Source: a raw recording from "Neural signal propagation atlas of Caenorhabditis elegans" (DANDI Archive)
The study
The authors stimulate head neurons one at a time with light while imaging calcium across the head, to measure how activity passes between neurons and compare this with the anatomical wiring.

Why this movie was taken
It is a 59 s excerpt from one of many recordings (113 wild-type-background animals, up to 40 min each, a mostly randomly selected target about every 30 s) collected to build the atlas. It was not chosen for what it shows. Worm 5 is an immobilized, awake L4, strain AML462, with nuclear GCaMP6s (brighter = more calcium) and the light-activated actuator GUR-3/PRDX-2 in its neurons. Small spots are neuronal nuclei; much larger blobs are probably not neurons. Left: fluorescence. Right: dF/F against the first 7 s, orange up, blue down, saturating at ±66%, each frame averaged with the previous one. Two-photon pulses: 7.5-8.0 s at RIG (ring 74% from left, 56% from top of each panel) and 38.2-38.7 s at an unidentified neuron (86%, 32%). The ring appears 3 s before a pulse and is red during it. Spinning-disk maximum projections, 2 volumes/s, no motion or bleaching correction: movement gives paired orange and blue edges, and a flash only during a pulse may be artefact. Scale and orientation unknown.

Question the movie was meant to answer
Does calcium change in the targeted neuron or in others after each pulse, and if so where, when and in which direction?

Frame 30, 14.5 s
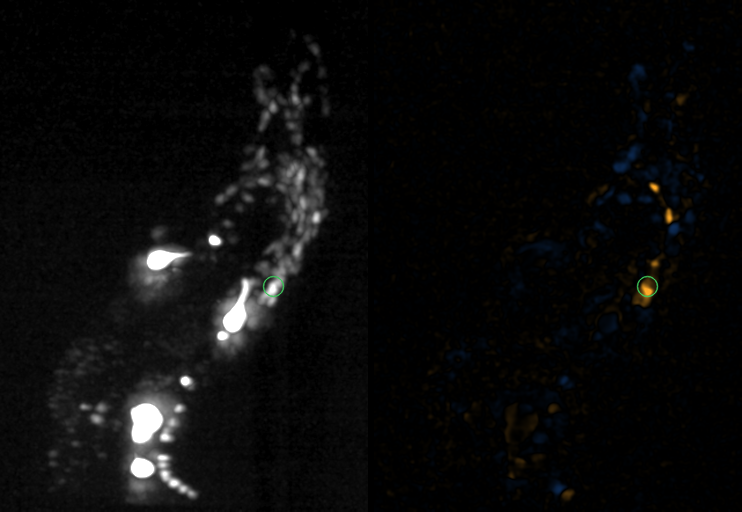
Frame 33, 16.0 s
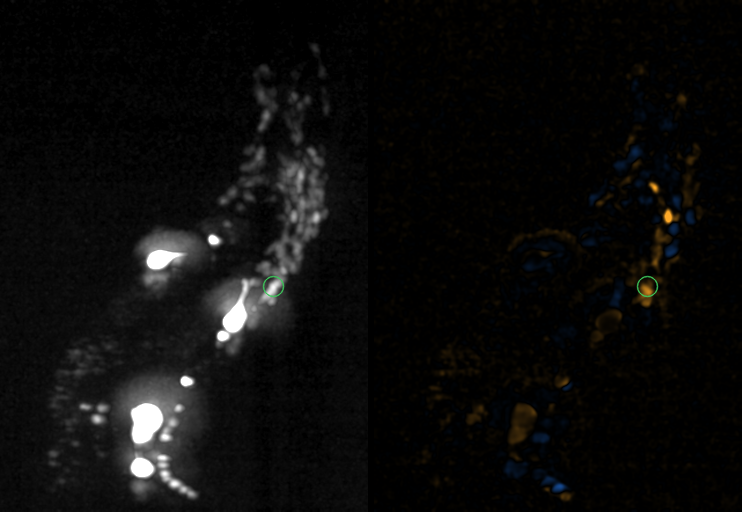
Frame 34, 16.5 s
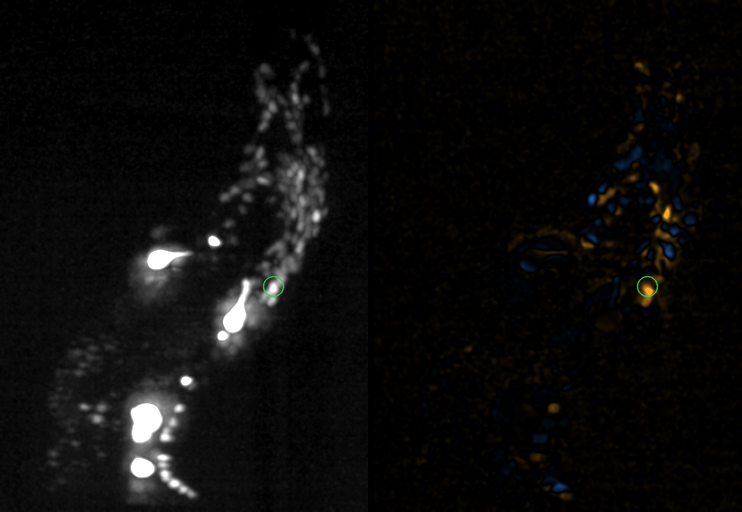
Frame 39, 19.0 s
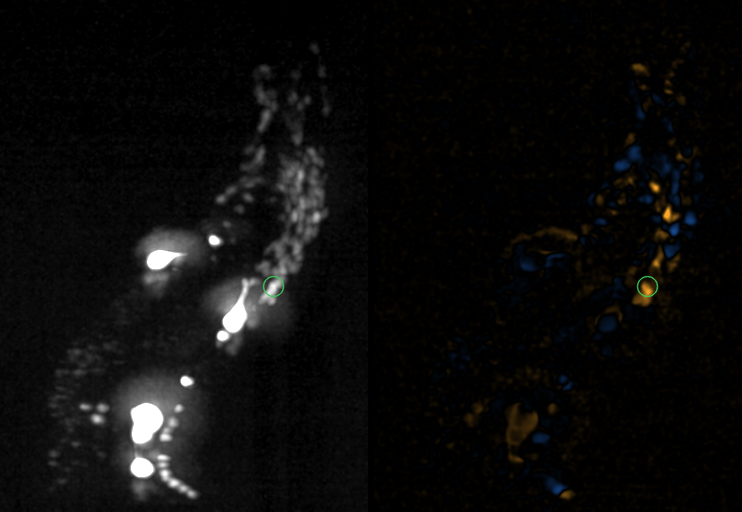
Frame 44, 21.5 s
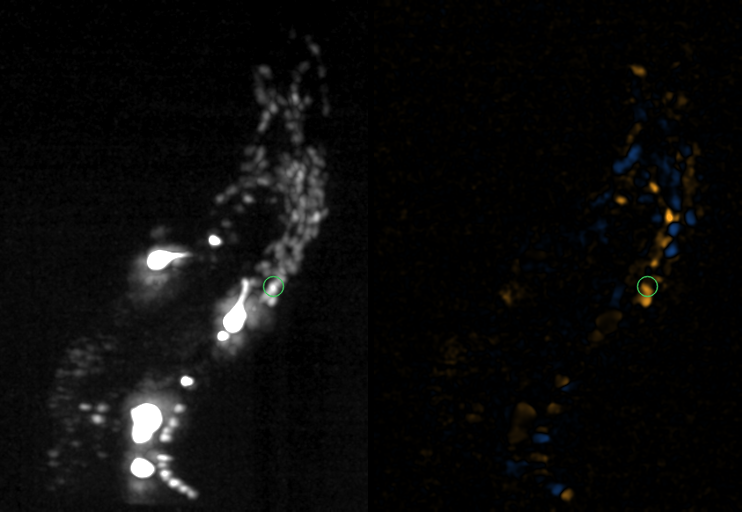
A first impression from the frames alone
One tonically bright neuron mirrors the responders with a similar lag at onset and at recovery. Seen: the two responders rise from about 10.5 s and fall from about 43 s. The outer-edge nucleus, among the brightest at the start, shows no clear loss at 14.5 s, a clear one at 16.5 s, stays low, starts recovering at about 47-49 s and is nearly back by 59 s. The delay is roughly 5 s at both transitions. Neighbouring losses do not recover in this way. Inference: this is the loss whose course best fits suppression tied to the raised group, directly or through a shared input. Calcium clearance or a slow modulator could set the lag. There is only one cycle, so coincidence remains possible.

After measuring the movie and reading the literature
A bright neuron dips while others fire
In one worm, after one neuron was stimulated, a steadily bright nerve cell slowly dimmed while eight measured spots brightened, and it later partly recovered; two of the other nine dimming spots in the head did the same, but with one cycle and unnamed cells the cause is untested.

The deciding tests could not be run: the clip has one cycle, no named partner cells, no repeat of the RIG pulse and no behaviour. So the cause of what follows is untested.

What is seen is a real dip. The bright outer-edge nucleus falls from about 94 to 56 counts and regains 58% of the loss. Both sweep directions show it, and the slow changes across 54 spots do not follow their sensitivity to fast depth jitter. Display clipping touches its brightest baseline frames and may shrink the dip slightly. Maximum projection can mix cells at different depths, and a slow focus change unlike the fast jitter is not ruled out.

The reader's timing is partly wrong. The fall is a slope starting near 10.5 s, indistinguishable from the responders' onset; the apparent contrast between 14.5 and 16.5 s is not a step, and frame 34 carries a movement blip. By half-change time the cell lags R1 and R2 by 5.25 s at the fall and 8.25 s at the return, and the 3 s difference has a 5-95% interval of 0.5-4.2 s. A ramp fit gave similar lags of 6-7 s. Equal lags are therefore not secure.

Nor is the cell alone. Three of ten falling spots recover at least 40%: this one and two that follow it at r = 0.97-0.98. Five of ten fall further. Eight of 54 spots rise and all eight return. In the ventral row, two of four measurable spots clearly take sides.

I read this as a wider antagonistic population change after the RIG pulse, about 45% likely. Antagonistic command groups that reach the ventral cord in immobilised worms are known (PMC7014571; PMC13661047). Against this stand the five spots that never return, the two ventral spots that hardly take part, and the need for at least two components (64% and 23% of variance in the 18 changing spots). A motor state is an inference.

Suppression by the responders remains possible: a low-pass copy of their signal explains 82% of the outer trace, but fits a neighbouring disc as well. Rising spots from other worms match this trace at r < -0.85 in 10 of 85 cases, against 5 of 15 in this worm, so correlation alone says little about a direct link. The second pulse precedes the recovery by about 8 s and could have caused it. Of five other movies, one has any comparably matched pair.

The source passages read expect inhibition to be visible in tonic cells but do not describe this event. What is left as new is one unreplicated case.

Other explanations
1. Direct or short-path suppression by the responders with slow integration (first reader), about 20%. For: responder mean low-passed with tau 8-10 s explains 81-82% of outer variance. Against: the same model gives 82% for the neighbouring disc at (304,177) with tau 15 s, hence not specific; fast residuals of outer with R1 and R2 are -0.16 and 0.14.
2. Recovery caused by the second pulse (38.2 s; target rising from 40.3 s), with an independent or RIG-evoked fall, about 25%. For: outer recovery begins at 46 s, after that rise; the longer return lag fits a separate cause. Against: R1 and R2 are also falling from 39-40 s and RIG was declining before the pulse, so the causes are inseparable. It could also be the trigger of a population change.
3. Depth drift, overlap in projection, or bleaching, about 10%. Against: checks listed above. For: maximum projection can mix cells at different depths, and a slow depth change unlike the fast jitter is not excluded.
GCaMP clearance: could stretch the fall; would not by itself delay recovery. (183,488) falls with a lag of only 0.75 s [0-3.0], though its 9% clipped pixels weaken this.

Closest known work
Nearest opened: PMC7014571 (Kaplan 2020; passages). Same: antagonistic groups in immobilised worms, with the signal reaching many ventral-cord neurons. Differs: named cells and command states; here the clip follows stimulation, cells are unidentified and one cell lags by several seconds.
PMC13661047 (opened, passages): AVA and RME anticorrelated, bistable, long-lasting. Differs: bacterial stimuli, named cells.
PMC8570696 (opened, passages): RIM stabilises reversals when depolarised and forward runs when hyperpolarised via gap junctions. Possible mechanism only.
PMC10632145 (source, opened, passages): inhibitory connections and tonic activity; not this pair.
PMC10942262, PMC6624016, PMC12768384: search openings only, not opened; population dynamics and motor-command models.
Left as new: only an unreplicated, unidentified case with a several-second lag.

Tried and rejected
Step loss at 14.5-16.5 s: rejected. Outer cell unique: rejected, but only 3 of 10 fallers recover well. Equal lag at both transitions: not supported by paired half-times, supported by ramp fit. One two-state variable: insufficient. Fast depth jitter: rejected as the cause of the slow dip. Lagged correlation as evidence of coupling: weak. Rising spots from other worms reach r < -0.85 against this cell at 0-12 s lag in 10 of 85 cases and at 4-9 s in 4 of 85, versus 5 of 15 and 4 of 15 in the same worm; the excess is some evidence of within-worm coordination, not of a direct link, and spots in a worm are not independent. The automatic count of 9 dip-and-recover spots in a check includes dim spots with weak partners (r about -0.6 to -0.7) and was not used.

